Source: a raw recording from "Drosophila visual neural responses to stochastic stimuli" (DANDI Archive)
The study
The authors image neurons of the motion-detection circuit in the optic lobe of living fruit flies during visual stimulation. In some flies they alter ion channel expression in single cell types, to ask how the timing of inputs to the direction-selective T4 and T5 cells relates to the speed tuning of motion detection.

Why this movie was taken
It is one of many recordings of Mi1, an excitatory medulla input to T4. This is a female control fly with no manipulation listed (Mi1_GC6f); other flies in the set carry, for example, a dominant-negative Shaker potassium channel in Mi1. Mi1 neurons express GCaMP6f (brighter when calcium rises), imaged by two-photon microscopy at 930 nm. Single fluorescence panel. The clip is an excerpt of 59.69 s (195 frames, about 0.31 s apart, each averaging 4 raw frames at a stated 13 Hz), so faster changes are blurred. Visual stimuli were used in the session, but what was shown during this clip is not stored. Stripes or uniform background flicker are probably stray stimulus light. Frames appear already motion-corrected, which can leave jumps and black margins; 4 raw frames with large shifts were moved back. Light smoothing, fixed contrast, no bleaching correction. Scale and orientation are not recorded. The clip was not chosen for its content and may be uneventful.

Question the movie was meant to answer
How does calcium in Mi1 neurons of a control fly vary over time during a visual-stimulus session, and where in the labelled tissue?

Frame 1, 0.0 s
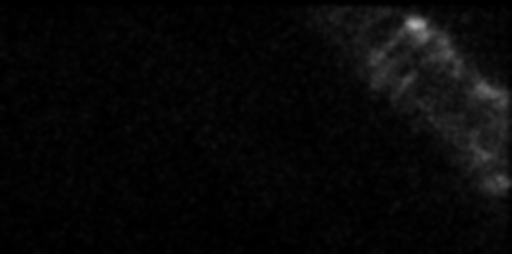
Mi1 neurons are columnar cells of the medulla, roughly one per visual column, so side-by-side Mi1 cells report neighbouring points in space. From other work, each sends a neurite through the medulla with arbors mainly in layers M1, M5 and M9-M10. L1, a lamina neuron that hyperpolarises to brightening, releases less glutamate when light increases. Relief of this inhibition, helped by parallel GABAergic pathways, depolarises Mi1; removing the glutamate-gated channel GluClα from the L1 targets alone does not abolish their ON responses [PMC6845231]. Calcium then enters, and Mi1 terminals release acetylcholine onto T4 dendrites in M10. T4 compares this input with differently timed neighbours to compute the direction of ON motion, so Mi1's response timing should help set speed tuning. This control fly provides the unmanipulated reference, with GCaMP6f brightening as calcium rises.

Here the Mi1 population forms a slanting band of neuropil with two brighter margins, joined in places by thin, dim strands crossing the band. The margins are probably two arbor layers and the strands the connecting neurites, although I cannot tell which side is distal. Most of the tissue is dim, consistent with low calcium, while a few patches along one margin and at the band's end are brighter. A single frame cannot separate raised calcium from denser arbors or stronger indicator expression; only changes over time can show which patches are active.

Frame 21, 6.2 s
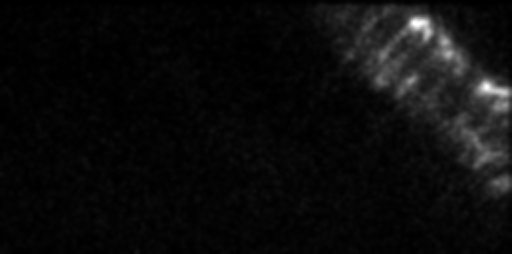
Mi1 calcium probably begins to rise across the columns after about 5 s, once the brain has already come back into focus. From about 0.9 to 3.1 s the arbors look blurred and shift position, and the crossing neurites and the opposite margin fade most, as expected if the brain moved partly out of the focal plane. At 4.0 s the patches along the bright margin and one crossing neurite become sharp and bright, while the cut-edge arbors of the opposite margin hardly change, so this first step is mainly refocusing.

From 5.2 to 6.2 s the change is different. The opposite margin, the far patch at the cut edge and the diffuse signal between processes all climb, with the cut-edge arbors about doubling, although the tissue is no sharper than at 4.0 s. Stray stimulus light, steady until then, starts to fluctuate at about the same time. A stimulus that relieves Mi1 of inhibition is therefore the likely cause. The same patches stay brightest throughout, suggesting dense arbors or strong GCaMP6f expression there as well.

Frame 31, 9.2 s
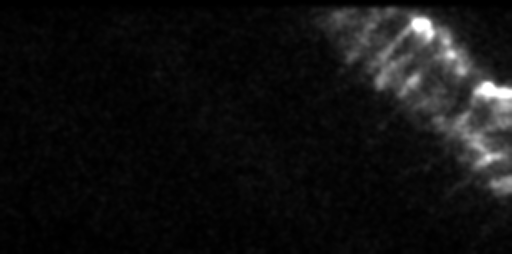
Mi1 calcium probably rises and falls across many columns together, following fluctuations of the visual stimulus, while smaller brain movements continue. The arbors brighten by 6.8-7.1 s, fall at 7.4-7.7 s, partly recover by 8.3-8.6 s, dip at 8.9 s and are brightest at 9.2 s. At 7.7 and 8.6 s the spots along the bright margin smear into a streak, so motion adds to the apparent loss of the spots, although at 8.6 s the population as a whole is no dimmer than at 8.3 s.

Stray stimulus light now varies strongly. It is bright at 8.3 s, dim at 8.6 s and bright again at 8.9-9.2 s, and the Mi1 signal makes the same moves about one frame, 0.3 s, later. This order is what an ON cell should show if brightening lowers L1's inhibition and calcium then enters. At 8.3 s the spots are well resolved yet dimmer than at 9.2 s, so focus alone does not explain the change. Both margins brighten, with large gains in the far patch at the cut edge, its neurite and the opposite arbors facing it; no travelling wave is evident.

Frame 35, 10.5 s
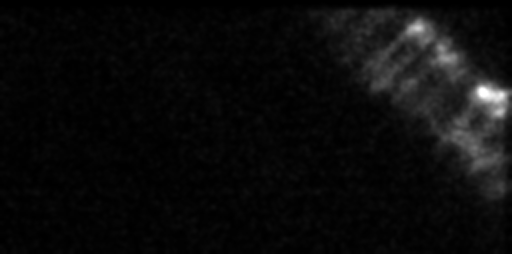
Mi1 calcium stays high across the visible columns until about 9.8 s and then probably falls as the stimulus fluctuations subside. From 9.2 to 9.8 s both arbor margins and the crossing neurites are at their brightest so far, despite slight smearing at 9.5 s. At 10.2 s the arbor spots and the opposite margin are modestly dimmer while the neurites, including the one from the far patch at the cut edge, remain well defined. Stray stimulus light has by then dropped back to about its steady level. Loss of ON drive, letting L1 and other inputs inhibit Mi1 again, would explain the fall.

At 10.5 s the loss deepens within one frame in both layers and in the diffuse signal between them, which simple blur should not darken. The neurites do soften, the far patch changes shape and the tissue shifts, so a change of depth contributes to this step. The two brightest patches are saturated at their cores until 10.2 s, and the far patch beyond that, so smaller calcium changes there would be hidden.

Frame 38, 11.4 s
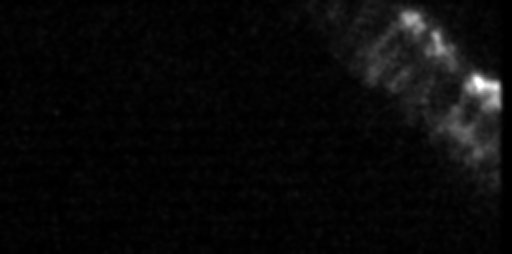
Mi1 calcium stays low after the fall at 10.5 s, while the arbors mostly come back into focus and then partly leave it again. At 10.8 s the middle patch of the bright margin resolves into separate spots, and by 11.1 s one crossing neurite is crisp and both margins are slightly brighter. Even so, the opposite margin and the end patch reach little more than half of their level at 9.8 s. Recovered focus without recovered signal supports a genuine shared calcium decline at the end of the stimulus fluctuations; stray light now varies only slightly. At 11.4 s the tissue shifts, and the spots and that neurite fade again, as expected from movement.

The far patch at the cut edge is the exception. It stays bright and saturated at its core while the other arbors are dim. Calcium might be clearing more slowly there, but this patch is partly cut off by the motion-correction margin, and the imaged depth may now favour it. It is therefore a poor guide to calcium, and no column shows a response of its own that can be separated from depth.

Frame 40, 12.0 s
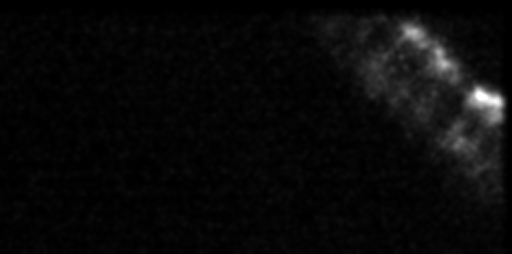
Mi1 calcium remains low in most columns, with no change that can be separated from brain movement, as the arbors come into focus for about one frame and then leave it. At 11.7 s the middle patch of the bright margin resolves into compact spots that brighten strongly, and parallel crossing neurites become crisp. By 12.0 s the spots merge into a dimmer streak, most of those neurites fade, and the tissue has shifted, leaving a wider motion-correction margin.

The gain at 11.7 s is uneven: the opposite margin facing the far patch at the cut edge dims while the middle spots brighten. A calcium rise filling whole Mi1 cells in all columns should lift both arbor layers, so a change in depth or tilt fits better. Stray stimulus light is also nearly steady, giving no sign of a stimulus event that could drive a response. A brief spontaneous rise in the middle columns is possible, but the simultaneous sharpening and blurring argue against it. The far patch remains saturated at its core.

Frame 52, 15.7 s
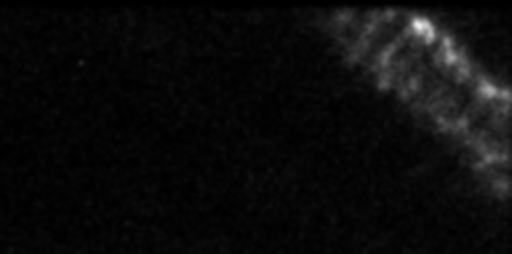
Mi1 calcium stays low across most columns until about 15.1 s and then probably rises in all of them as a new bout of stimulus light begins. During the quiet period the far patch at the cut edge slowly loses its excess signal. It is saturated at 12.6 s, dims through 13.8 and 14.5 s, and by 15.7 s is weaker than the end patch. Its neurite to the opposite margin, distinct at 13.8 s, is lost as well, so a change of depth probably explains most of this local loss, although slow clearance of calcium there could contribute.

From 15.1 to 15.7 s the end patch, the middle spots, both parts of the opposite margin and the diffuse signal brighten together by about 40-80%. The tissue becomes less sharp rather than sharper, so refocusing cannot easily explain it. Stray light starts to fluctuate again at about the same time, roughly 10 s after its first onset. An ON response that relieves Mi1 of inhibition is therefore the best explanation.

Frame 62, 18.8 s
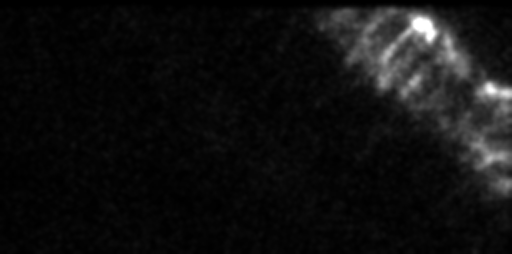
Mi1 calcium continues to rise across the columns while the stimulus light fluctuates, then stays raised. From 15.7 to 16.6 s the end patch saturates and the opposite margin and the diffuse signal between processes brighten with it. The neurite linking the end patch to the opposite margin becomes a crisp process and persists to 18.8 s. Brightening of both layers and the neurites between them is what calcium entry into whole Mi1 cells should give. The signal then keeps a plateau with small ups and downs and rises again at 18.8 s, after several frames of brighter stray light, as expected if each brightening further lowers L1's inhibition.

The far patch at the cut edge behaves differently. It is weak at 16.6-17.2 s, then brightens through 17.8 and 18.2 s to near saturation at 18.8 s, while the end patch stays in view. A stimulus reaching those columns later is possible. However, the middle spots dim for part of this time and the gap beside the far patch darkens, so a gradual tilt of the tissue is at least as likely.

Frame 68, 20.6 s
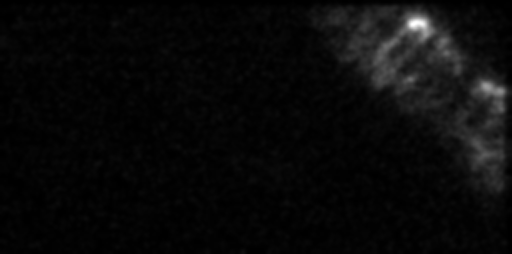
Mi1 calcium falls across all visible columns after 20.0 s, as the second bout of stimulus fluctuations ends. At 20.3 s both arbor margins dim together, yet the end patch's neurite, the middle spots and the far patch keep nearly the same layout. At 20.6 s the loss deepens in every column, and the whole population has lost almost half its signal in about 0.6 s. Stray light fluctuates strongly until 19.7 s and is back near its steady level by 20.6 s. Loss of ON drive, letting L1 and other inputs inhibit Mi1 again, would explain the fall, at a speed compatible with GCaMP6f decay. The tissue shifts and the neurites soften at 20.6 s, so movement in depth adds to the last step. The fall comes about 10 s after the earlier one, again with the stimulus subsiding, which makes chance movement a less likely cause of both.

Before this, the far columns stay bright but show no clear calcium event of their own. At 19.4-19.7 s their patch lengthens as fine neurites appear beneath it; at 20.0 s those neurites fade while middle spots sharpen, an exchange of structures that favours tilt.

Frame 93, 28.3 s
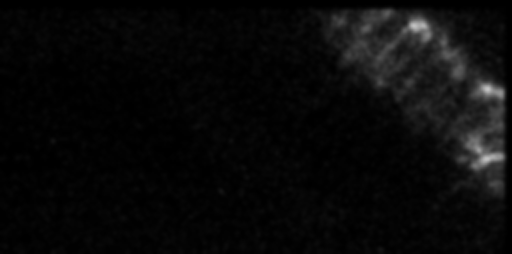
Mi1 calcium continues its shared fall, stays low for several seconds, and rises again in all columns from about 25 s as the stimulus light resumes its fluctuations. At 21.8 s the end patch, its neurite and the far patch are still resolved but clearly dimmer, which supports a real decline. At 23.1 s the neurites blur out, so motion contributes to that frame, but the signal remains as low at 24.6 s, when a short crossing neurite is distinct again. The low level is therefore mostly low calcium in the absence of varying light.

From 24.6 to 25.8 s both margins and the diffuse signal between them about double without becoming sharper. ON input that relieves Mi1 of inhibition fits this, although the end patch's neurite also returns and refocusing contributes there. The population peaks at 27.4 s, one frame after a bright moment of stray light, and then declines by 28.0 s.

By 28.3 s the end and middle columns are dimmer while the far patch and a cut-edge arbor of the opposite margin stay bright and the arbor sharpens. A local response there is possible, but tilt fits the sharpening better.

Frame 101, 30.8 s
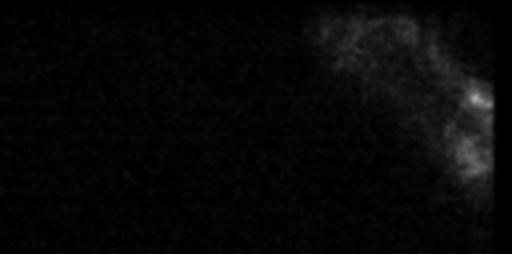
Mi1 calcium stays raised until about 29 s and probably then declines as the third bout of stimulus fluctuations ends, with brain movement overlapping the fall. At 28.6 s the end patch, its neurite, the middle spots and the far patch brighten together for about one frame. By 29.2 s the end patch has dimmed and its neurite has faded. Meanwhile the opposite-margin arbor near the cut edge opens into a curved branch and is at its brightest. As this branch is newly resolved structure, tilt explains the exchange better than calcium moving between columns.

From 29.5 to 30.8 s the whole population loses about a third of its signal while stray light returns to its steady level. Both layers dim, as loss of ON drive should produce, but nearly all fine branches blur and the tissue shifts, so part of the loss is focus. The far patch survives best.

At 29.2-29.5 s a thin process leaves the opposite margin, away from the band. Mi1 axons are known to end in M10, while their cell-body fibres run outward from the distal medulla. If this is such a fibre, the opposite margin is probably distal.

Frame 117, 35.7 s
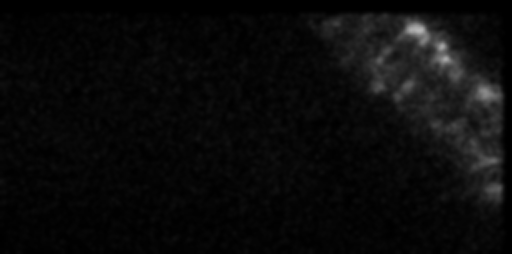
Mi1 calcium stays low while the stimulus light is steady and probably rises across the columns from about 35.4 s, when the light begins to fluctuate again. The arbors are still blurred at 31.7 s, and at 32.3 s the middle spots resolve while remaining dim. They brighten at 33.2 s while the opposite margin stays diffuse, then fade by 34.2 s. With steady light and a signal mainly in one arbor layer, a change of depth or tilt fits this better than a response.

At 34.8 s the end patch brightens and its crossing neurites reappear, while the far patch weakens and the stray light is still steady. The end patch therefore probably leads because its depth came into focus first, not because activity spread between columns. At 35.4-35.7 s the middle spots, far patch, opposite margin and the diffuse signal between them all climb together as stray light brightens. ON input relieving Mi1 of inhibition would produce this shared step, about 10 s after the previous one. Some cut-edge neurites also become crisp, so refocusing still contributes.

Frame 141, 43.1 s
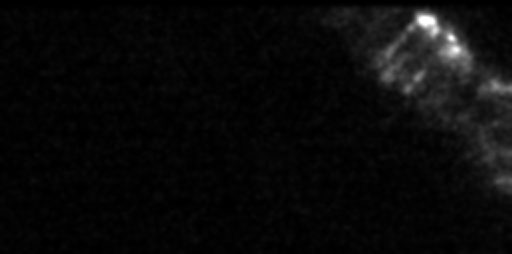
Mi1 calcium is probably raised across the columns until about 40 s, during a bout of fluctuating stimulus light, and then falls; the later brightening at the band's end is mainly a change of depth. The population peaks at 37.5 s, soon after brighter stray light, dips by 38.5 s after a dim moment, and peaks again at 40.0 s. Both layers take part, as ON input to whole Mi1 cells should produce. At 39.4 s the end patch is weaker while the middle spots are bright, so focus also shifts between columns.

After 40.0 s the signal halves by 40.9 s in all columns as the stray light becomes steady. At 40.6 s the arbors are smeared, so motion adds to that step, but the short neurites are resolved again and dim at 40.9 s, which supports a real decline.

From 41.8 to 43.1 s the end patch saturates, the middle spots brighten, and several neurites and their opposite-margin endings sharpen, yet the stray light remains steady. The far patch and most of the opposite margin beyond the middle columns change much less and the tissue shifts, so refocusing with tilt is more likely than a response.

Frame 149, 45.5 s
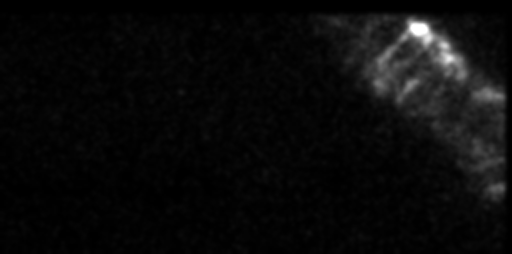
Mi1 calcium probably remains low until about 44.6 s and then rises in the end and middle columns as a new bout of stimulus light begins. By 44.0 s both arbor layers and the crossing neurites dim together while keeping nearly the same layout, and the softer arbors at 44.3 s suggest that motion adds to the minimum. The stray light is steady over this time, so the fall is probably not a stimulus response; it mostly undoes the brightening gained by the depth change at 43.1 s. At 44.6 s the middle spots and neurites are well resolved again yet dim, consistent with low calcium.

By 45.2 s the end patch saturates, and the middle spots, neurites, their opposite-margin endings and the diffuse signal between them all brighten. The stray light begins to vary at about the same time, some 10 s after the previous onset, so relief of inhibition by a stimulus is a good explanation. However, the first step comes within a frame of any visible change in the light, the far patch hardly brightens, and at 45.5 s cut-edge arbors reappear as the middle spots dim slightly. Depth or tilt therefore still contributes.

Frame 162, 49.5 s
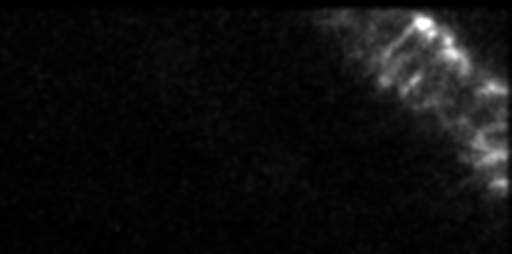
Mi1 calcium probably rises twice across the columns, at 47.4 s and again from 49.2 s, each time following brighter stimulus light. At 46.2 s the opposite margin and cut-edge arbors soften while the end patch dims, so motion contributes to the first low. Stray light brightens at 47.1 s, and at 47.4 s the middle spots, far patch and opposite margin brighten, with branched arbors standing out near the cut edge. The light then dims at 47.7 s, and the arbors are lower by 48.0 s. From 48.6 s the light is bright in most frames, and by 49.2-49.5 s both layers and the same branched arbors are bright again. A delay of about 0.3 s between light and signal suits an ON response reported by GCaMP6f.

At 48.9 s a long crossing neurite is sharp while most arbors are only moderately bright, so general blur does not explain the lower signal. That neurite shows mainly as a dot at 47.4 s but as a beaded rod at 49.5 s, so the imaged depth differs between the peaks and refocusing also contributes. The interval of about 2 s between the peaks follows the light and need not reflect a rhythm within Mi1 or the brain. The end patch's saturated core cannot help here.

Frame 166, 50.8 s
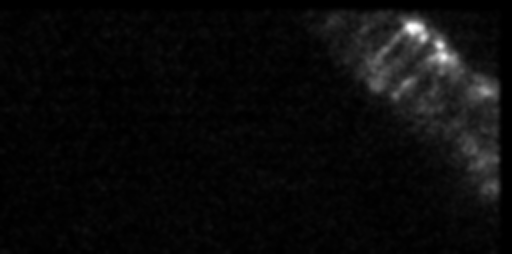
Mi1 calcium stays raised across the visible columns until about 50.2 s, then falls by 50.8 s as the bout of stimulus fluctuations ends, with a depth change overlapping the fall. Through 50.2 s the end patch, its neurite, the far patch and the cut-edge arbors remain bright. The middle rod-like neurite meanwhile shrinks to a dim dot, so the imaged depth is already changing.

At 50.5 s that neurite returns and the middle spots are bright, whereas the far patch and cut-edge arbors dim. This mixed change fits tilt better than columns responding separately. By 50.8 s the end patch's saturated core shrinks and the middle spots and diffuse signal dim, yet several parallel neurites are crisp. General blur therefore does not explain this loss. Stray light is bright until about 50.2 s and has returned close to its steady level by 50.5 s, so the decline probably reflects fading ON drive and renewed inhibition of Mi1 by L1 and other inputs. The cut-edge branches dissolve as the tissue shifts, so their larger loss is probably partly motion.

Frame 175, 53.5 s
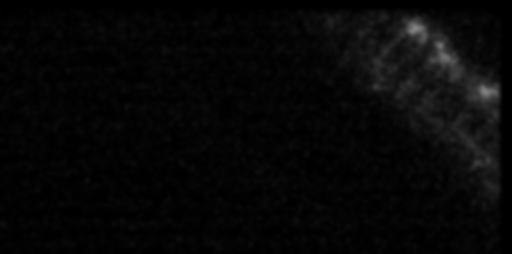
Mi1 calcium keeps falling across the visible columns and is low by 53.5 s, with the stimulus light now steady and depth changes interrupting the decline. At 51.1 s both arbor layers, the crossing neurites and the diffuse signal dim within one frame. The neurites also soften, so motion contributes, but at 51.7 s the middle spots are well resolved and still dimmer than at 50.8 s. This supports a shared decline, probably from the loss of ON drive once the light stopped fluctuating, with L1 and other inputs inhibiting Mi1 again.

At 52.3-52.6 s the end patch brightens again and its neurite becomes crisp, while the middle spots stay weak and the cut-edge arbors fade. A local response is possible, but the light shows no matching change and tilt fits better, because by 52.9 s the patch and neurite have faded and the far patch stands out.

At 53.5 s the spots and the end neurite remain resolved yet dim, so blur alone does not explain the low signal. A thin process now appears along the opposite margin, showing that the imaged depth has also changed.

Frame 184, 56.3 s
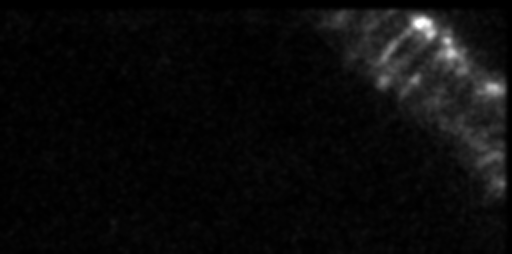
Mi1 calcium rises again across the visible columns from about 55 s, as stimulus light resumes its fluctuations after a quiet period. At 54.2 s the middle spots and far patch are still partly resolved but dim, as at 53.5 s, and the thin process along the opposite margin has gone. All arbors smear at 54.5 s, so motion adds to that minimum. The end patch starts to brighten at 54.5-55.1 s before the other arbors do, which fits refocusing.

From 55.4 s the far patch and parts of the opposite margin exceed their 53.5 s level although the arbors are softer, which better focus cannot easily explain. At 56.0 s both layers, the neurites and the diffuse signal between them brighten together, as expected if relief from inhibition lets calcium into whole cells. From 56.0 to 56.3 s the end neurite and a shorter parallel one sharpen into rods while the spaces between them darken and the far patch shrinks, so depth change dominates there. The climb takes over a second, longer than a single brief ON response should need in GCaMP6f, but a run of light fluctuations could build it up. The onset again comes about 10 s after the previous one.

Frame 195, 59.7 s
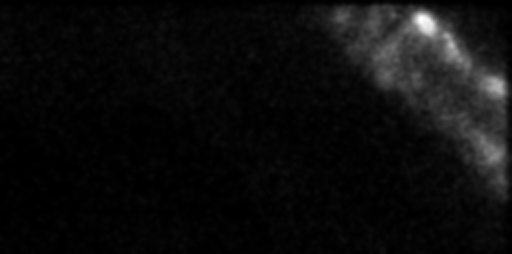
Mi1 calcium stays raised across the visible columns while the stimulus light fluctuates, with peaks near 57.2 and 59.1 s, before the brain moves out of focus at the end. Stray light is bright at 56.6-56.9 s, and both arbor layers, the end neurite and the diffuse signal peak by 57.2 s. The light dims at 57.5 s, and the population is lower by 57.8-58.2 s. At 57.8 s the short parallel neurite also shrinks to a diffuse dot while the far patch stays bright, so a depth change or tilt adds to that dip.

The light brightens again at 58.8 s, and at 59.1 s the far patch, cut-edge arbors and diffuse signal between the layers brighten together. Relief from inhibition about 0.3 s after each brightening would produce this pattern, as in the earlier bouts, although the cut-edge branches also sharpen at 59.1 s, so refocusing contributes. By 59.7 s the neurites dissolve and the middle spots smear, yet the total signal persists. Blur can spread light from the arbors, so calcium is probably still raised but its pattern is lost. No column shows a response of its own that can be separated from movement.

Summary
Mi1 cells carry ON signals through the medulla. From other work, brightening reduces L1's glutamate release and, together with GABAergic pathways, relieves inhibition of Mi1 [PMC6845231]. Calcium then enters, and acetylcholine release excites T4. Here, GCaMP6f reports calcium in two probable arbor layers joined by crossing neurites, while brain movement repeatedly changes which processes are imaged.

The Mi1 population alternates between about 5 s of raised and 5 s of low calcium. Stray light outside the labelled tissue shows the probable cause: it is nearly steady for 5 s, then fluctuates for 5 s, six times. Mi1 brightens from about 5, 15, 25, 35, 45 and 55 s and falls again from about 10, 20, 30, 40 and 50 s. Within the bouts, smaller peaks such as those at 9.2, 27.4, 47.4 and 59.1 s follow brighter stray light by about 0.3 s. Depth changes add local brightening that does not follow the light, for example at 4.0, 33.2 and 43.1 s, and blur limits some frames.

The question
Mi1 calcium varies mainly with the stimulus, in a cycle of 10 s, and in all visible columns together. Mean signal is about 1.6 times higher in the fluctuating than in the steady periods, and it is higher at every level of sharpness, so focus alone cannot explain it. Both layers, the crossing neurites and the diffuse signal take part. The rise is about 1.8- to 2-fold along the sampled opposite margin and about 1.3- to 1.8-fold in the end, middle and far patches, where saturation and depth hide part of the change. Two other control recordings show the same 10 s alternation of stray light and Mi1 signal; a third shows a Mi1 cycle nearer 12 s.

No single-column response is separable from tilt. The stray light gives bout timing and coarse changes in brightness, but not the pattern on the screen, and averaging over 0.31 s blurs the response kinetics. The 0.3 s delay is therefore only one frame.

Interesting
1. Within the bouts, brighter stray light is followed one frame later by a brighter Mi1 signal (correlation about 0.55). The match is better within a bout than when light and signal are taken from different bouts. This sign is what an ON cell should show. Confidence is moderate, since stray light only samples the stimulus and focus varies. Unaveraged frames aligned to the stored stimulus would give the response filter, for comparison with flies carrying the dominant-negative Shaker channel.

2. The far patch stays bright until about 13 s, some 3 s after the other arbors dim. It might clear calcium more slowly, but the imaged depth probably favoured it, since this did not recur clearly in later cycles. Confidence is low. Imaging a calcium-insensitive fluorophore alongside GCaMP6f would test it.

3. A thin process leaves the opposite margin at 29.2-29.5 s, and averaging the frames of the stimulus bouts shows several spaced along that margin, all running away from the band. If they are cell-body fibres, that margin is distal and the end, middle and far patches lie in the proximal layer near T4 dendrites. Confidence is moderate. A z-stack with a T4 marker would settle it.

